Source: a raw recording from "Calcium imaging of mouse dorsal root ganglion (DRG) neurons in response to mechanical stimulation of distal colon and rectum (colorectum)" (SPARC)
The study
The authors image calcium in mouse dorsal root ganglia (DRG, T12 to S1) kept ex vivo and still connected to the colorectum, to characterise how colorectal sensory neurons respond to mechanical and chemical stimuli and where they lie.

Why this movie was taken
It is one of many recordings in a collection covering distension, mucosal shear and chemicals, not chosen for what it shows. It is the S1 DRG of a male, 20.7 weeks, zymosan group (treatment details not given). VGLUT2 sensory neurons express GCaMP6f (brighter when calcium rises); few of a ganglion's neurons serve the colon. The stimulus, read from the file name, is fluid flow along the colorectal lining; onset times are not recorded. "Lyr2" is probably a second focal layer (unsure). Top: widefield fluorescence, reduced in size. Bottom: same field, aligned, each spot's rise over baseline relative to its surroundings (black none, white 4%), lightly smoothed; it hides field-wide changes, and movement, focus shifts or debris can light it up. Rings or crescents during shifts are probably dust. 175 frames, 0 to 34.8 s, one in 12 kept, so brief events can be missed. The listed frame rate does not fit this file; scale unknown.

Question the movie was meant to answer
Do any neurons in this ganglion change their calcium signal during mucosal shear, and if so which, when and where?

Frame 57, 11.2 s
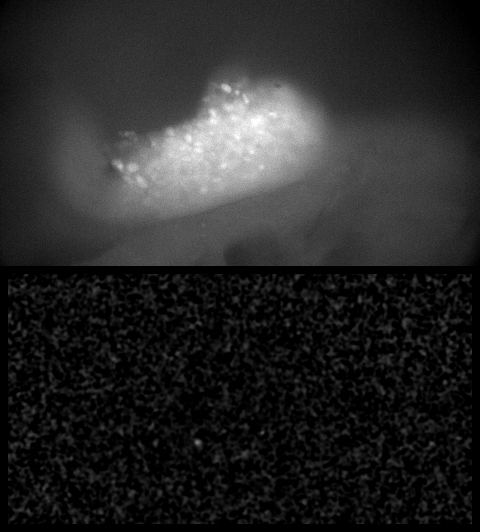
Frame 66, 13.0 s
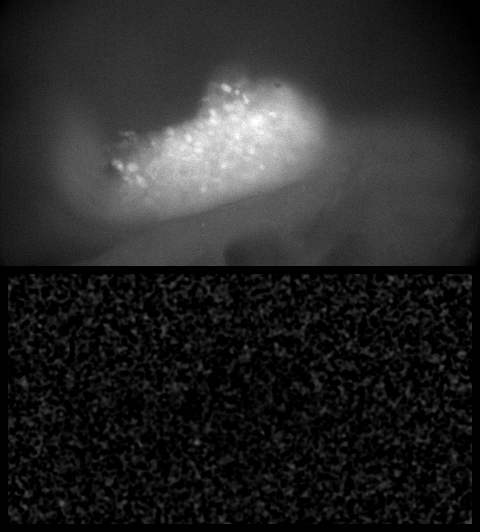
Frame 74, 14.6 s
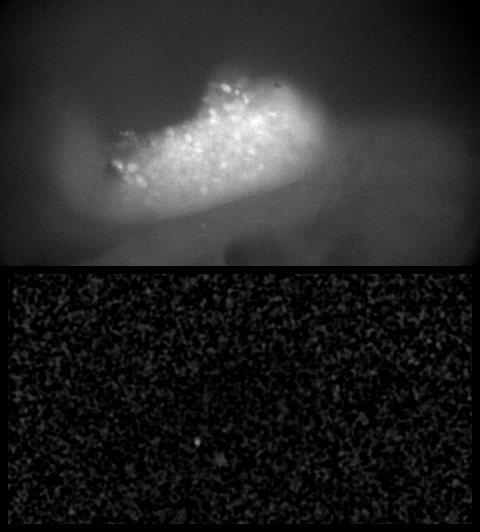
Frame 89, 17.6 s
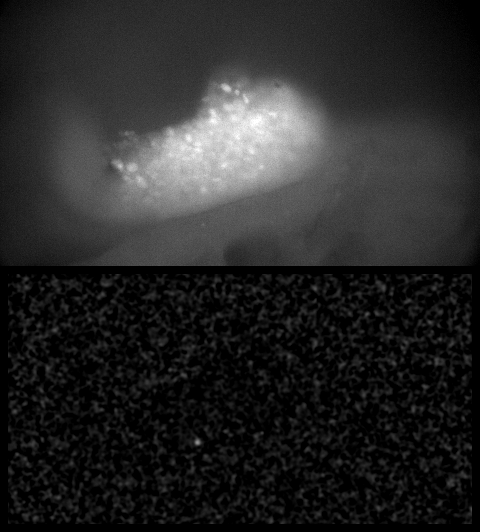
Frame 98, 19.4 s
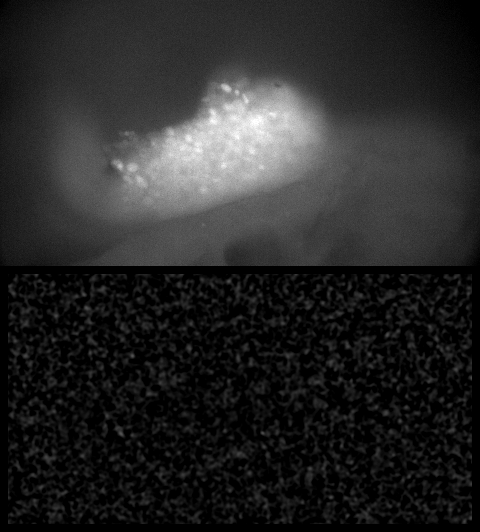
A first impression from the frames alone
One dim neuron holds raised calcium for about 10 s, wholly inside the displacement period but locked to neither end. Seen: a compact spot climbs from about 9.4 s, is clear from 10.8 to 18.8 s at roughly 2-3.5% over its surroundings, and is nearly gone by 19.4 s, while the ganglion holds still in its displaced position. It is absent at 4.8 s and from 20.8 to 32.8 s. Inference: repeated spikes keep calcium entering one soma. Onset about 5 s after the probable start of flow and offset about 6 s before its probable end do not fit a simple slowly adapting mechanoreceptor. Slow recruitment (mediator release from epithelium, sensitisation after zymosan, gradual build-up of shear at the ending) and an ongoing spontaneous burst remain open. Earlier notes report the same neuron rising late in a companion shear recording and not in distension of this layer, which would suit a mucosal afferent.

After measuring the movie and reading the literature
One sensory neuron waxes and wanes regardless of flow
One nerve cell in a mouse sacral ganglion raised its calcium for about ten seconds during fluid flow through the colon, but it rose at a different time on a second flow run and was already raised and changing before any stimulus in a third run, so its activity looks ongoing or irregular rather than a clean flow response.

Coupling to flow cannot be settled here: no dedicated no-flow recording or valve log exists, the cell did rise in both shear runs, and it was quiet in one of the two distension runs. What follows concerns one cell in one mouse.

A sensory neuron's calcium is evidence about the gut only if it follows what is done to the gut. The first reader saw one dim neuron brighten for about ten seconds during flow, locked to neither end. That observation is right. In independently registered raw fluorescence the spot rises about 2.8% between 10.8 and 18.8 s, with half-times of 10.2 and 19.6 s, while the ganglion's displacement begins at 4.6 s and ends at 26.4 s without a step in between. It exceeds all 400 comparison positions and is the size of a cell body.

Its meaning changes with the other recordings of the ganglion. In the second shear run the same cell stays quiet for about the first 13 s of flow, climbs to 5% by 21-26 s, and is still raised by 3.4% after flow has ended. One published spike lasts about 1.3 s in these cells, so repeated firing is likely, though spikes are not resolved at this frame rate.

The first reader noted no response in distension of this layer. That holds for Lyr2, but in Lyr1 distension the cell was already raised before anything moved: 4 percentage points above its level before shear, which none of 300 other positions matched, and drifting down 2.4% before the first displacement. Later it is the strongest compact change in the ganglion, falling, rising by 3.2%, and falling again. The same trace is in unregistered frames. Averaging and sampling cannot create such changes.

The best account is a neuron with ongoing or self-sustaining, slowly waxing and waning activity, seen in three of four runs. A colon afferent recruited slowly and variably, with long after-discharge, remains possible: chance alone would place both shear onsets within flow about 5-10% of the time, and an earlier unrecorded stimulus could explain the raised signal before distension. A pure mucosal afferent is unlikely. Mechanism, and whether the cell serves the colon, are untested.

The nearest study uses the same preparation and reports S1 shear responders, but not this timing or pre-stimulus activity in the passages read. The source paper's shear traces were filtered above 0.3 Hz, which would largely remove such a plateau. Ongoing calcium activity in sensory ganglia is already documented. The useful point is a caution: for this cell, one run would have suggested a shear response that the other runs do not cleanly support.

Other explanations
1) Colon afferent truly driven by flow and also by distension or wall movement, with slow and variable recruitment (contraction, mediator release) and after-discharge: about 24%. For: 2 of 2 shear episodes begin during flow; the later Lyr1 distension changes fall in its movement-rich part; after-discharge could explain the raised pre-distension signal. Against: 5.5 s versus 14 s delays, opposite relation to flow end, falls as well as rises, no response in Lyr2 distension; S1 muscular-mucosal cells were reported absent. 2) Pure mucosal afferent: about 3%; it changes in Lyr1 distension and is active before it. 3) Motion, focus or processing artefact: about 2%. Against: no displacement step at onset or offset, absent at matched null positions, same place in three runs, present in unregistered raw frames. A focus difference between runs cannot easily raise one site by 6 null SDs while 300 others stay, but could for a body at one exact depth. 4) Debris or hot pixel, or a non-neuronal source: about 1%; expression is driven by VGLUT2-Cre.

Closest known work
Nearest: PMC6513768 (opened): same preparation and stimuli; 791 afferents; S1 has 19.7% mucosal plus LT and HT muscular cells, no muscular-mucosal; Fig. 3C caption is a typical shear response. Same: shear-period GCaMP6f responses in S1. Left as new: late, sustained, unrepeatable timing and activity before stimulation in one S1 cell; not described in the passages read. PMC11017743 (opened): ongoing calcium activity in L4 DRG in vivo, about 10% of neurons in controls and 32% after CFA. Same kind of phenomenon; differs in being paw/joint, GCaMP6s, lidocaine-verified. PMC7991386 (opened): source method. PMC10105732 (opened): Piezo2 in colonic mucosa and afferents; possible mechanism only. PMC11144134 (abstract only): enterochromaffin cells near vagal endings; lead only.

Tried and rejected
Motion/focus: tested by sub-pixel registration, motion regression, 400 matched null positions and unregistered raw frames; rejected. Averaging or excerpting: the display panel's smoothing and local subtraction cannot have made the signal, since it is in raw frames; reduction in size and 1-in-12 sampling cannot create a 9-s plateau but do hide single spikes. Simultaneous-camera duplicate: rejected. My first trace in Lyr1 distension used a wrong-signed sub-pixel offset and understated the signal; corrected. The first pre-distension contrast comparison (1.064 vs 1.031) had no null; a registered comparison with 300 positions now supports it. Chance test of coupling to flow: inconclusive (P 0.05-0.10). Positive control: the same measurement finds cell C (y 184, x 206) rising up to about 8% in Lyr2 distension from about 4 s to 13 s, close to the first distension step.

